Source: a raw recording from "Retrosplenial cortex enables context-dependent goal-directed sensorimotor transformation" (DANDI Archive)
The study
Thirsty head-fixed mice can lick for water within 1 s of a 3 ms deflection of one whisker, rewarded only during one of two background noises (alternating every 20 trials); licking after a 10 ms tone is always rewarded. The authors ask how context changes cortical activity from sensation to movement.

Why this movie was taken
One of many widefield sessions, not chosen for its content. Awake mouse PB185 (female; genotype not given), left dorsal cortex through the cleared skull. jRGECO1a: brighter means more population calcium; single cells are not resolved. One greyscale dF/F panel, black -2.8% to white +7.8%, each pixel's 25th percentile subtracted. Anterior right, lateral up, midline along the bottom; the top right corner is outside the brain and can flicker. Clip 0-29.85 s, 200 frames, 15 raw frames averaged each (about 0.15 s), lightly smoothed; pixels 27.8 µm. Brown noise (whisker rewarded). Whisker deflections 2.9 and 24.8 s; no-stimulus trial 14.1 s; no lick response in any; no laser listed. Approximate positions (x from left, y from top, %): whisker S1 (36,42), whisker S2 (34,26), auditory (26,18), tongue/jaw S1 (61,41), tongue/jaw M1 (74,52), anterolateral motor (80,66), whisker M1/M2 (70,81), retrosplenial (43,90). Blood volume and motion are uncorrected; other movements are unlisted.

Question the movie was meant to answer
Does cortical brightness change around the whisker deflections, the no-stimulus trial or at other times, and if so where, when and in what order?

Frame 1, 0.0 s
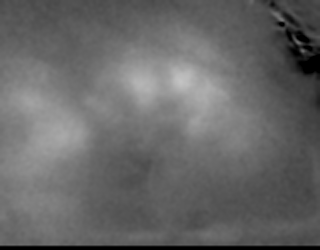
This is the left dorsal cortex of an awake, thirsty mouse, with jRGECO1a reporting the pooled calcium of many neurons and their processes, so a brighter patch probably means more local spiking and synaptic input. In mice generally, a whisker deflection travels through brainstem and thalamus to whisker S1, with whisker S2 and whisker motor cortex following within tens of milliseconds. Licking engages tongue/jaw sensory and motor areas. Each frame here averages about 0.15 s, so the earliest steps of that relay will merge. Brown noise makes the whisker rewarded, yet the mouse will not lick to either deflection, so the test is whether sensory cortex responds and how far activity spreads without the reported action.

Nearly 3 s before the first deflection, the cortex is already active in a patterned way. Two foci, roughly 4-5% above their own low baselines, sit anterior to whisker S1 and just lateral and posterior to tongue/jaw S1, with a weaker arm running through tongue/jaw S1. A broader posterior patch probably lies in visual cortex. Whisker M1/M2 and most medial cortex stay near baseline. Ongoing face or limb movement, or spontaneous fluctuation, could explain this; uncorrected blood volume may contribute.

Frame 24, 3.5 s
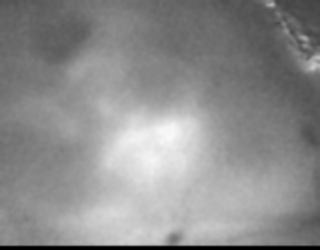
The whisker deflection reaches sensory cortex, and a much larger active state follows it. By 3.0 s, one time step after the deflection, jRGECO1a in whisker S1 rises by about 2.3% to roughly 3%, its steepest step so far, and whisker S2 rises by 1.3%. Whisker M1/M2 rises by only 0.8%. Focal whisker S1 and S2 responses are known from similar tasks [PMC8285666]; any delay to motor cortex is hidden within one step. The brain edge jumps only at 3.3 s, so motion does not explain this first rise.

From 3.3 s whisker M1/M2 and retrosplenial cortex climb to about 5%, and probable limb and trunk somatosensory cortex to about 7% by 3.5 s. Coming 0.4 s or more after the deflection, with the brain edge disturbed, this fits body movement or arousal better than the relay itself. The deflection may have triggered it, but one trial cannot separate that from coincidence.

Beforehand, posterior cortex swung from bright to below baseline, probable snout cortex flared to about 7% at 2.0 s, and a tongue/jaw burst held 6-7% from 2.4 to 2.7 s, probably facial movement. That burst collapsed by 2.9 s, before the whisker S1 rise, so the deflection probably did not end it.

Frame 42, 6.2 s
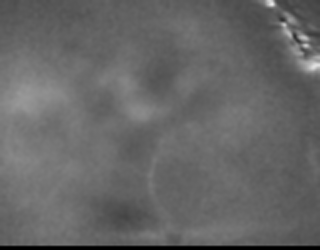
Limb and trunk somatosensory cortex stays active and then surges again, probably because a bout of body movement continues. jRGECO1a there dips slightly at 3.9 s and by 4.3 s exceeds the display maximum (7.8%), about 1.4 s after the deflection. That is far too late for a direct whisker relay, and whisker S1 itself stays at about 4%, which strengthens the movement or arousal reading.

A posterior focus, probably visual cortex, reaches about 7% by 4.4 s and outlasts the surge, as expected if arousal or movement raises visual activity. The anterior part of the limb patch and the frontal motor areas fade first; a posterior remnant, perhaps hindlimb or trunk, persists at 5.3 s. By 5.6 s a broader posterior state replaces it, with visual cortex near 6% and whisker S1 at 4-5%. The brain edge changes again then, so another movement is plausible. By 6.2 s most cortex is only about 1-2% above baseline, retrosplenial cortex has fallen close to baseline, and a weak focus just anterior to whisker S1 resembles the earlier ongoing activity.

A thin curved line from the midline, probably a vessel, stays bright as the calcium signal falls, so blood changes or brain shift contribute locally.

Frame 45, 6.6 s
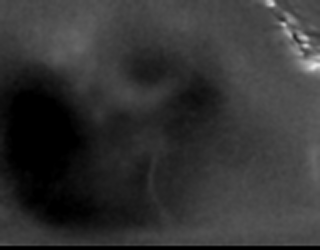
Posterior cortex swings into a deep trough, probably because much of its ongoing population firing briefly stops. Visual cortex, about 2% above baseline at 6.2 s, dips with retrosplenial cortex at 6.3 s, partly recovers at 6.5 s, then falls below the display minimum (-2.8%) by 6.6 s, with the trough reaching along the medial edge toward retrosplenial cortex. Auditory cortex and frontal motor areas stay near baseline, so this is regional, not a uniform loss of light.

The focus just anterior to whisker S1 survives the first dip, then fades as neighbouring cortex toward tongue/jaw S1 goes dark.

No stimulus is listed here, 3.7 s after the deflection, so this looks internally generated. Retrosplenial cortex swings with visual cortex, from -0.7% up to 1.1% and back to -1.3% in successive steps. Voltage imaging in awake mice shows bouts near 5 Hz shared by these two areas [PMC12894671]. Such a rhythm would be blurred and undersampled at 0.15 s per step, so the match is only suggestive. Blood volume changes, usually slower, could deepen the trough but hardly explain the rebound.

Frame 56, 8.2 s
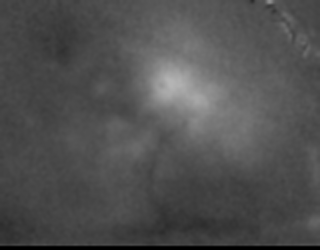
Face and limb cortex briefly take opposite states, much of lateral cortex then falls quiet, and orofacial cortex finally becomes active, probably as the mouse starts a jaw, lip or snout movement. At 6.8 s a trough spans orofacial S1 while limb and trunk cortex is mildly raised across a sharp border. Visual cortex rebounds then and falls again one step later; repeated swings of this speed argue against blood volume alone.

Probable snout cortex brightens to about 2% at 6.9-7.1 s. By 7.4 s jRGECO1a is below -2.8% across about a fifth of the imaged cortex, from visual cortex through whisker S1 to orofacial S1, the widest trough so far, perhaps a shared loss of drive in a quiet moment. Snout cortex flares weakly again at 7.5 s with a frontal focus medial to tongue/jaw M1, while limb cortex regains baseline at 7.7 s as lateral S1 is low again.

By 8.0 s faint foci mark both orofacial S1 and tongue/jaw M1, so their order is unresolved. By 8.2 s activity reaches about 5% in snout or lip cortex and extends through tongue/jaw S1, with a weaker arm into tongue/jaw M1, as expected if motor and sensory areas for the face engage together. No stimulus is listed; the brain edge changes near 8.0 s, supporting movement.

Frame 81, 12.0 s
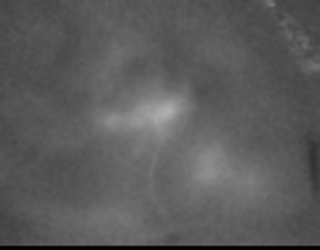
Activity moves between body-part maps, from strong orofacial bursts to whisker S1 and then to cortex medial to it, with no listed stimulus. Spontaneous facial, whisker and perhaps limb movements would explain this, though internally generated activity is also possible.

Orofacial S1 peaks near 6% at 8.4 s and fades by 8.9 s while a broad anterior arc, including tongue/jaw M1, stays raised. The strongest facial activity so far follows: probable snout cortex exceeds 7.8% at 10.1 s and again at 10.4 s. Between them, at 10.2 s, it falls to about 3.5% beside a trough across tongue/jaw S1, as two quick snout movements might produce. Paired foci at 9.4 and 10.8 s point to separate facial subregions rather than one fading response.

Whisker S1 and cortex toward S2 brighten at 11.3-11.4 s as orofacial S1 goes dark. By 11.9 s a compact focus anteromedial to whisker S1 reaches about 7%, then shrinks by 12.0 s to a band of about 4%, perhaps bordering forelimb cortex. A frontal focus near whisker M1/M2 accompanies these states, consistent with sensory-motor coupling.

Whisker S1 rises by about 1.7% in one step at 11.3 s, almost as steeply as after the deflection, so single-trial responses need caution.

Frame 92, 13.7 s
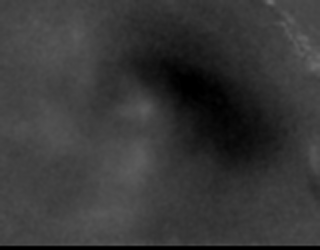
Sensorimotor cortex for the face swings rapidly between active states, then its anterior part falls nearly silent, with no listed stimulus. By 12.3 s the band curves around whisker S1 toward S2, with the frontal focus still raised. At 12.6 s activity centres on tongue/jaw S1, but by 12.9 s it is back at the anterior border of whisker S1 while tongue/jaw S1 dips. After a lull at 13.1 s, jRGECO1a flares to about 6-7% just anterior to whisker S1. Brief facial or whisker movements remain the likeliest drive.

By 13.7 s a trough below -2.8% spans tongue/jaw S1 and M1, while visual cortex stays near baseline. This probably reflects a shared loss of excitatory drive, perhaps as orofacial movement stops. Its deepest part lies beside the flare site, so it is not simply that focus's undershoot. A fall within 0.4 s is fast for blood volume, though blood or motion may deepen it.

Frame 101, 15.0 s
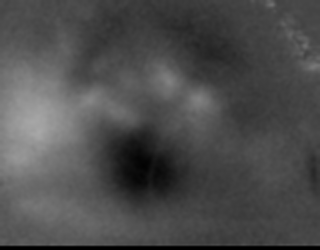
Cortex keeps switching between regional states through the no-stimulus trial, so large changes need no whisker input, yet whisker S1 itself shows no brisk rise. It gains only about 0.3% at 14.1 s and then falls, against 2.3% after the first deflection, which supports that earlier step being evoked. Orofacial recovery is under way by 13.8 s. At 14.1 s jRGECO1a reaches about 4% just anterior to whisker S1, with a broader rise across tongue/jaw S1, which goes beyond recovery from the trough. A facial movement is plausible.

By 14.4 s tongue/jaw S1 is still active while whisker S1 and medial cortex fall near or below -2.8%. Tongue/jaw M1 dips by 14.6 s, then separate facial foci return. By 15.0 s the remaining trough sits in probable limb and trunk cortex, the area that surged after the first deflection. That contrast leaves room for a stimulus-triggered movement then, but two trials cannot establish it.

Probable visual cortex rises from a small focus at 14.4 s to a broad patch of about 4% by 15.0 s. With limb cortex so quiet, whole-body movement is an unlikely drive; internal fluctuation or a change in arousal fits better.

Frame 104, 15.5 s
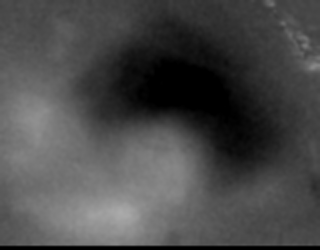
Face and limb maps trade states again, as they did at 6.8 s: orofacial cortex falls nearly silent as limb and trunk cortex turns active, about 1.4 s into the no-stimulus trial. The face falls first. By 15.2 s the facial foci have faded into a trough of about -2% while limb cortex is still low, so simple mutual suppression is unlikely. Limb cortex returns to about baseline by 15.3 s and reaches about 2-3% by 15.5 s. By then a trough below -2.8% centres near tongue/jaw S1, with lower cortex reaching whisker S1 and tongue/jaw M1. Opposite changes across a sharp border argue against a uniform blood or light change.

Facial movement may be stopping as limb movement or a posture shift begins, though limb rebound is possible. Visual cortex peaks around 15.2-15.3 s, before limb cortex becomes active, and fades as a focus of about 4% grows in or near retrosplenial cortex, consistent with internally driven posterior activity.

This limb rise without a deflection weakens the case for a stimulus-triggered first surge, although it is much smaller.

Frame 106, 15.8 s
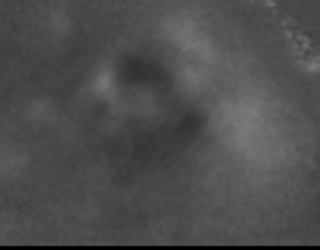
The face-limb opposition collapses within about 0.3 s, and most of dorsal cortex returns to near baseline. Limb and trunk cortex and the retrosplenial focus fade first: by 15.6 s both are clearly dimmer, while the core of the trough around tongue/jaw S1 is still below -2.8%. Limb cortex therefore loses activity before the face map recovers, so renewed orofacial firing is unlikely to have shut it down. A limb movement or posture shift may simply have been brief.

Orofacial cortex then regains at least 2-3% of jRGECO1a signal in one 0.15 s step, too fast for blood volume alone and consistent with excitatory drive returning. Recovery is uneven: tongue/jaw M1 and a strip lateral to tongue/jaw S1 overshoot to about 2%, as does a small focus between whisker S1 and S2, while pockets near tongue/jaw S1 remain slightly low. Motor cortex may be leading a new facial movement, but rebound from the quiet state would look similar, and the rise is small.

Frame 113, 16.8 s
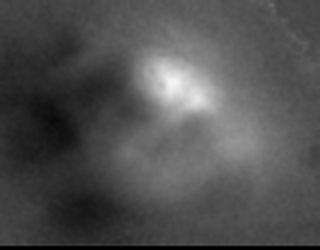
Orofacial cortex bursts from near silence, probably driven by a new lip, snout or jaw movement, with no listed stimulus. The small motor overshoot at 15.8 s did not lead into this: by 16.1 s a trough covers tongue/jaw S1 and M1, favouring transient rebound. Meanwhile foci brighten briefly around whisker S1 and toward S2.

At 16.2 s a sharply rounded trough occupies probable snout or lip cortex. A frontal arc including tongue/jaw M1 rises to about 2% at 16.4 s while snout cortex stays low, but it collapses by 16.5 s, when the deepest loss moves medially into limb and trunk cortex. A faint focus then appears at the former snout trough. There jRGECO1a reaches about 7% by 16.6 s, and the burst extends anteriorly into tongue/jaw S1 by 16.8 s. A weaker focus near tongue/jaw M1 is present again at 16.6 s. Motor cortex could therefore have started the sequence, but because the arc vanishes first, no clear lead is shown.

Recruitment within about 0.15 s favours synchronous firing over blood changes, and the quiet brain edge argues against a large shift. Preceding silence may have primed a rebound. Limb cortex rises only modestly, while probable visual cortex and cortex near retrosplenial fall, so this is not global arousal.

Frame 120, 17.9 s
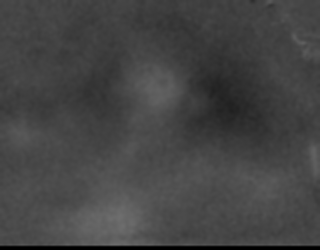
Facial sensory cortex reorganises its burst rather than simply spreading it, probably as movement shifts between parts of the face. By 17.1-17.3 s activity reaches its broadest extent, exceeding 7.8% near tongue/jaw S1 and 4-5% in tongue/jaw M1, while posterior cortex rebounds from a trough below -2.8% at 17.0 s. By 17.4 s the main activity has moved back to a compact area just anterior to whisker S1, and jRGECO1a there reaches the display maximum by 17.6 s. A weaker frontal focus between tongue/jaw M1 and whisker M1/M2 accompanies it, consistent with sensory-motor coupling, and cortex near retrosplenial rises by 17.7 s.

By 17.9 s the S1 focus has dropped to about 1%, with a trough around tongue/jaw S1 and M1, probably because its drive stopped. In Thy1-jRGECO1a mice the indicator half-decays in 0.11-0.18 s [PMC6181368], though virally expressed jRGECO1a takes about 0.39 s [PMC4846379]. Calcium alone could therefore account for much of so fast a loss. The brain edge changes simultaneously, so motion may add to it.

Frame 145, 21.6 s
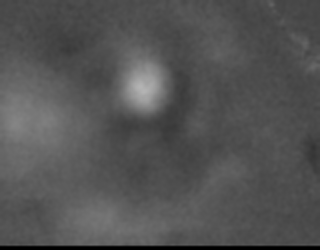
Face cortex switches between discrete sensory modules with no listed stimulus, probably as the mouse moves the snout, lips and jaw in turn. At 18.5 s activity sits in tongue/jaw S1 and between whisker S1 and S2, while probable snout or lip cortex between them dips. By 19.1 s tongue/jaw S1 and M1 are raised together beside a sharply rounded trough in that snout area. Almost the same rounded area is active at 21.6 s, with jRGECO1a near 5%, which fits a fixed body-part territory gaining and losing drive.

The two territories are not strictly reciprocal: at 20.3-20.4 s a trough near -2.8% spans both and extends frontally, probably a shared loss of drive. It is already deep at 20.3 s, before the brain edge shifts further, so motion is not the main cause.

By 20.6 s tongue/jaw S1 and M1 rebound to about 2%, while the snout area stays low. Visual cortex falls below -2.8% by 20.9 s together with retrosplenial cortex, stays low until 21.3 s as the facial foci flare, and reaches about 2% by 21.6 s, so posterior activity is still fluctuating and does not follow the face.

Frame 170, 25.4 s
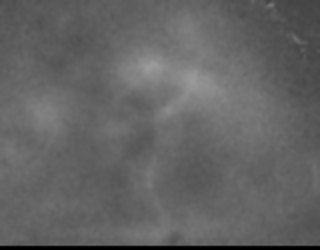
The second whisker deflection evokes a brief response in whisker S1 and S2, just after facial cortex finishes another movement-like burst. At 21.9 s the anterior border of whisker S1 flares to about 5% without a stimulus. Activity then moves through probable snout cortex into tongue/jaw S1, reaching 6-7% by 22.7 s with a weaker rise in tongue/jaw M1. Snout cortex flares to about 7% at 23.3 s beside a deep anterior trough and is itself low by 23.9 s, leaving modest limb and visual activity that persists at 24.8 s.

By 24.9 s, one step after the deflection, jRGECO1a in whisker S1 rises by about 1.8% to roughly 3%, and S2 by 1.5%, close to the sites that rose after the first deflection. Whisker M1/M2 rises by 1.0% in the same step, so any order is hidden. Whisker S1 drops back one step later, while the smaller motor and retrosplenial rises persist. Whisker S1 was already edging up at 24.8 s, so ongoing activity may contribute.

At 25.4 s most cortex is slightly higher and facial foci reach about 3%, but no limb surge follows. The first surge was therefore not an obligatory part of the sensory response; movement or arousal explains it better. Vessel-like lines stand out, so blood or motion may contribute to the widespread rise.

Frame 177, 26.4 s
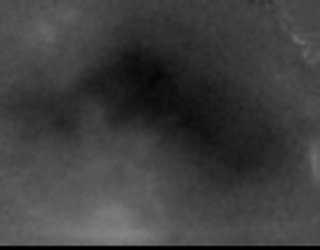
Sensory cortex passes activity between territories, then face cortex goes dark, probably as brief facial movements start and stop. Tongue/jaw S1 is most active at 25.5 s. Probable snout cortex peaks at about 5-6% at 25.6 s, 0.8 s after the deflection and too late for a direct relay. At 25.8 s its activity extends toward whisker S1, while a patch in or near auditory cortex reaches about 4-5%. Self-generated sound or internal activity could drive that patch, since no tone is listed.

A trough in medial and limb cortex at 25.6 s is replaced by one in visual cortex, which deepens toward -2.8% by 26.3 s as cortex near retrosplenial stays mildly raised, so posterior areas do not act as one.

Snout cortex flares again to about 4% at 26.1 s and fades by 26.3 s. One step later a trough runs from there through tongue/jaw S1 to tongue/jaw M1, while visual cortex partly recovers. Drive to the face network has probably stopped, though the brain edge changes simultaneously, so motion may add to the fall, as at 17.9 s.

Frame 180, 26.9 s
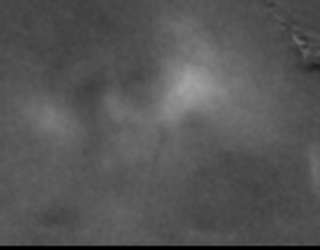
Facial sensory cortex recovers from its quiet state in pieces, probably as a new jaw or lip movement begins, about 2 s after the deflection and too late for a direct whisker relay. By 26.6 s the trough splits into a rounded part in probable snout cortex and a part near tongue/jaw S1, with a slightly brighter strip between. That strip becomes a curved rim around the snout trough by 26.7 s, then jRGECO1a reaches about 4% just lateral to tongue/jaw S1 by 26.9 s, with a weaker arm toward tongue/jaw M1. Snout cortex recovers last, supporting separate facial territories with different drive.

Probable visual cortex peaks first, at about 3% by 26.7 s, and is fading as the facial focus grows, while cortex near retrosplenial has dropped by 26.6 s.

The brain edge has already changed at 26.6 s while the trough persists, then drifts only slightly during recovery, so motion does not explain this sequence.

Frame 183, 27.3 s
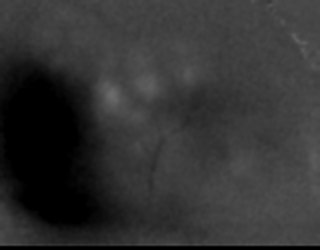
Visual cortex drops abruptly into its broadest trough yet, probably because much of its population falls quiet together. At 27.2 s visual cortex is still near or slightly above baseline. One step later jRGECO1a is below -2.8% across most of it, reaching toward auditory and retrosplenial cortex. Other cortex dims less, and the brain edge changes before the drop, not with it, so a simple shift fits poorly. The trough resembles those at 6.6 and 20.9 s, which suggests a recurring posterior state. A calcium-insensitive tdTomato recording from another mouse in this dataset shows single-step visual falls of at most about 1.4%, so blood or motion alone is an unlikely cause of a fall exceeding 3%.

Face cortex meanwhile changes modules, fitting a continuing facial movement. Activity lateral to tongue/jaw S1 peaks at about 4-5% at 27.0 s, with a separate whisker S1 focus of about 3%, 2.2 s after the deflection and too late for a direct relay. Snout cortex lights up by 27.2 s as the whisker focus fades. By 27.3 s three weak foci remain, including whisker S1 again, while tongue/jaw S1 dips.

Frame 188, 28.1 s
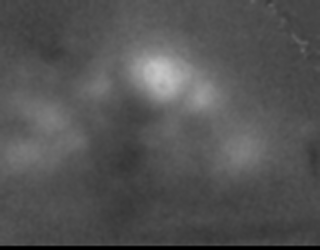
Face cortex bursts twice within half a second, probably as the snout and jaw make repeated movements; at about 2.8 and 3.3 s after the deflection, both bursts are too late for a whisker relay. A trough of about -2% covers tongue/jaw S1 and frontal cortex at 27.4 s. One step later jRGECO1a reaches about 5% from snout cortex into tongue/jaw S1, while limb cortex dips. By 27.8 s only a weaker tongue/jaw focus remains; by 27.9 s, within face cortex, only snout cortex is strongly active. Both are active by 28.1 s, supporting separately driven facial territories. A frontal focus medial to tongue/jaw M1 strengthens to about 2% then, consistent with motor coupling, though a faint earlier rise leaves the order unclear.

Visual cortex largely recovers by 27.4 s, dips again to about -1% or lower at 27.6 s as the face bursts, and is active in patches by 27.9 s. This dip, rebound and second dip, 0.3 s apart, repeats the pattern seen at 6.3-6.9 s and fits a fast posterior fluctuation in firing better than a change in blood volume, though its true frequency is not resolved.

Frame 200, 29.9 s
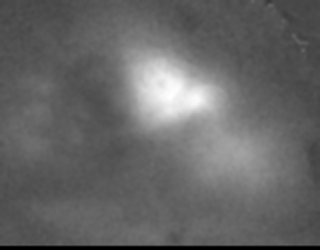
Face cortex ends the clip with one of its strongest bursts, about 5 s after the deflection, so self-generated snout or jaw movement is a likelier drive than whisker input. At 28.4 s, jRGECO1a reaches about 7% in tongue/jaw S1, with an arm into tongue/jaw M1, while whisker S1 dips. By 28.7 s a trough spans whisker S1 and snout cortex; the brain edge changes too, so motion may exaggerate the fall.

The next burst builds stepwise. A frontal arc including tongue/jaw M1 holds 2-3% at 28.7-28.9 s while facial S1 is weaker. Tongue/jaw S1 reaches about 5% by 29.1 s beside a snout trough, snout cortex joins by 29.4 s as the frontal arc fades, and both are active at 29.6 s. By 29.9 s both near the display maximum, with tongue/jaw M1 at about 3-4%. Motor drive could precede sensory feedback here, but the arc may be leftover activity.

Across the clip, both deflections were followed within one step by small rises at the same whisker S1 and S2 sites, about 2.3% and 1.8% in S1, and the no-stimulus trial was not. Spontaneous rises there can be nearly as steep, so two trials support an evoked response without proving it; larger facial activity dominates.

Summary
Sensory cortex maps the body, and linked motor areas drive movement and receive feedback about it. Here jRGECO1a shows small whisker-evoked responses within much larger ongoing activity in a mouse awaiting a whisker cue. Facial foci are active before any stimulus (0.0-2.7 s). One step after each deflection, whisker S1 and S2 rise briefly (3.0 and 24.9 s). After the first, probable limb and trunk cortex surges from 3.3 s and again at about 4.3 s, with retrosplenial and whisker motor cortex, most like movement or arousal. Much of lateral cortex falls quiet at 7.4 s. From then on, probable snout and tongue/jaw cortex repeatedly flare, fade and trade places, most strongly at 10.1-10.4, 17.3-17.7 and 29.9 s, often with frontal partners. Face and limb maps briefly oppose each other at 6.8 and 15.5 s. Posterior cortex drops abruptly at 6.6, 20.9 and 27.3 s. Self-generated facial movement is the likeliest drive of most activity. Blood volume and motion remain uncorrected, though a calcium-insensitive recording from another mouse shows much smaller local steps.

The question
Yes, in part. Whisker S1 rises by about 2.3% within one step of the first deflection and 1.8% after the second, with S2 up 1.3% and 1.5% and whisker M1/M2 up 0.8% and 1.0%. The sites match, and whisker S1 shows no such step in the no-stimulus trial (14.1 s). Spontaneous whisker S1 rises can be as steep (11.3, 21.9 s), so two trials support an evoked response rather than prove it. S1, S2 and motor cortex rise in the same 0.15 s step, so their order is unresolved. The limb, retrosplenial and motor surge comes later, from 3.3 s, and only after the first deflection, so it is not an obligatory sensory response; a movement triggered by the deflection is possible. Most other changes, including the largest facial bursts, follow no listed stimulus. Two deflections without a lick comparison cannot isolate context or choice.

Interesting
1. Snout and tongue/jaw territories probably receive separate drive: one dips beside the other (19.1, 29.1 s), yet both burst at 29.9 s. Moderately sure. Face video with touch mapping in the same mouse would test this.

2. Frontal partners seem to shift with the active sensory map. The frontal focus lies toward whisker M1/M2 when cortex bordering whisker S1 is active (11.9-12.0, 21.9 s), medial to tongue/jaw M1 during snout bursts (2.0, 17.6 s), and closest to tongue/jaw M1 during tongue/jaw bursts (17.3 s). This could reflect matched sensory-motor loops. Fairly sure of the co-activation, unsure of its cause or direction. Unaveraged frames, seed correlations across sessions and local silencing would test it.

3. Visual cortex dips, rebounds and dips again about 0.3 s later (6.6-6.9, 27.3-27.6 s), sometimes with retrosplenial cortex. Voltage imaging in awake mice shows bouts near 5 Hz shared by these areas [PMC12894671], which 0.15 s steps would undersample. Low to moderate confidence. The unaveraged frames, with pupil and body tracking, would show whether this is a rhythm tied to internal state.

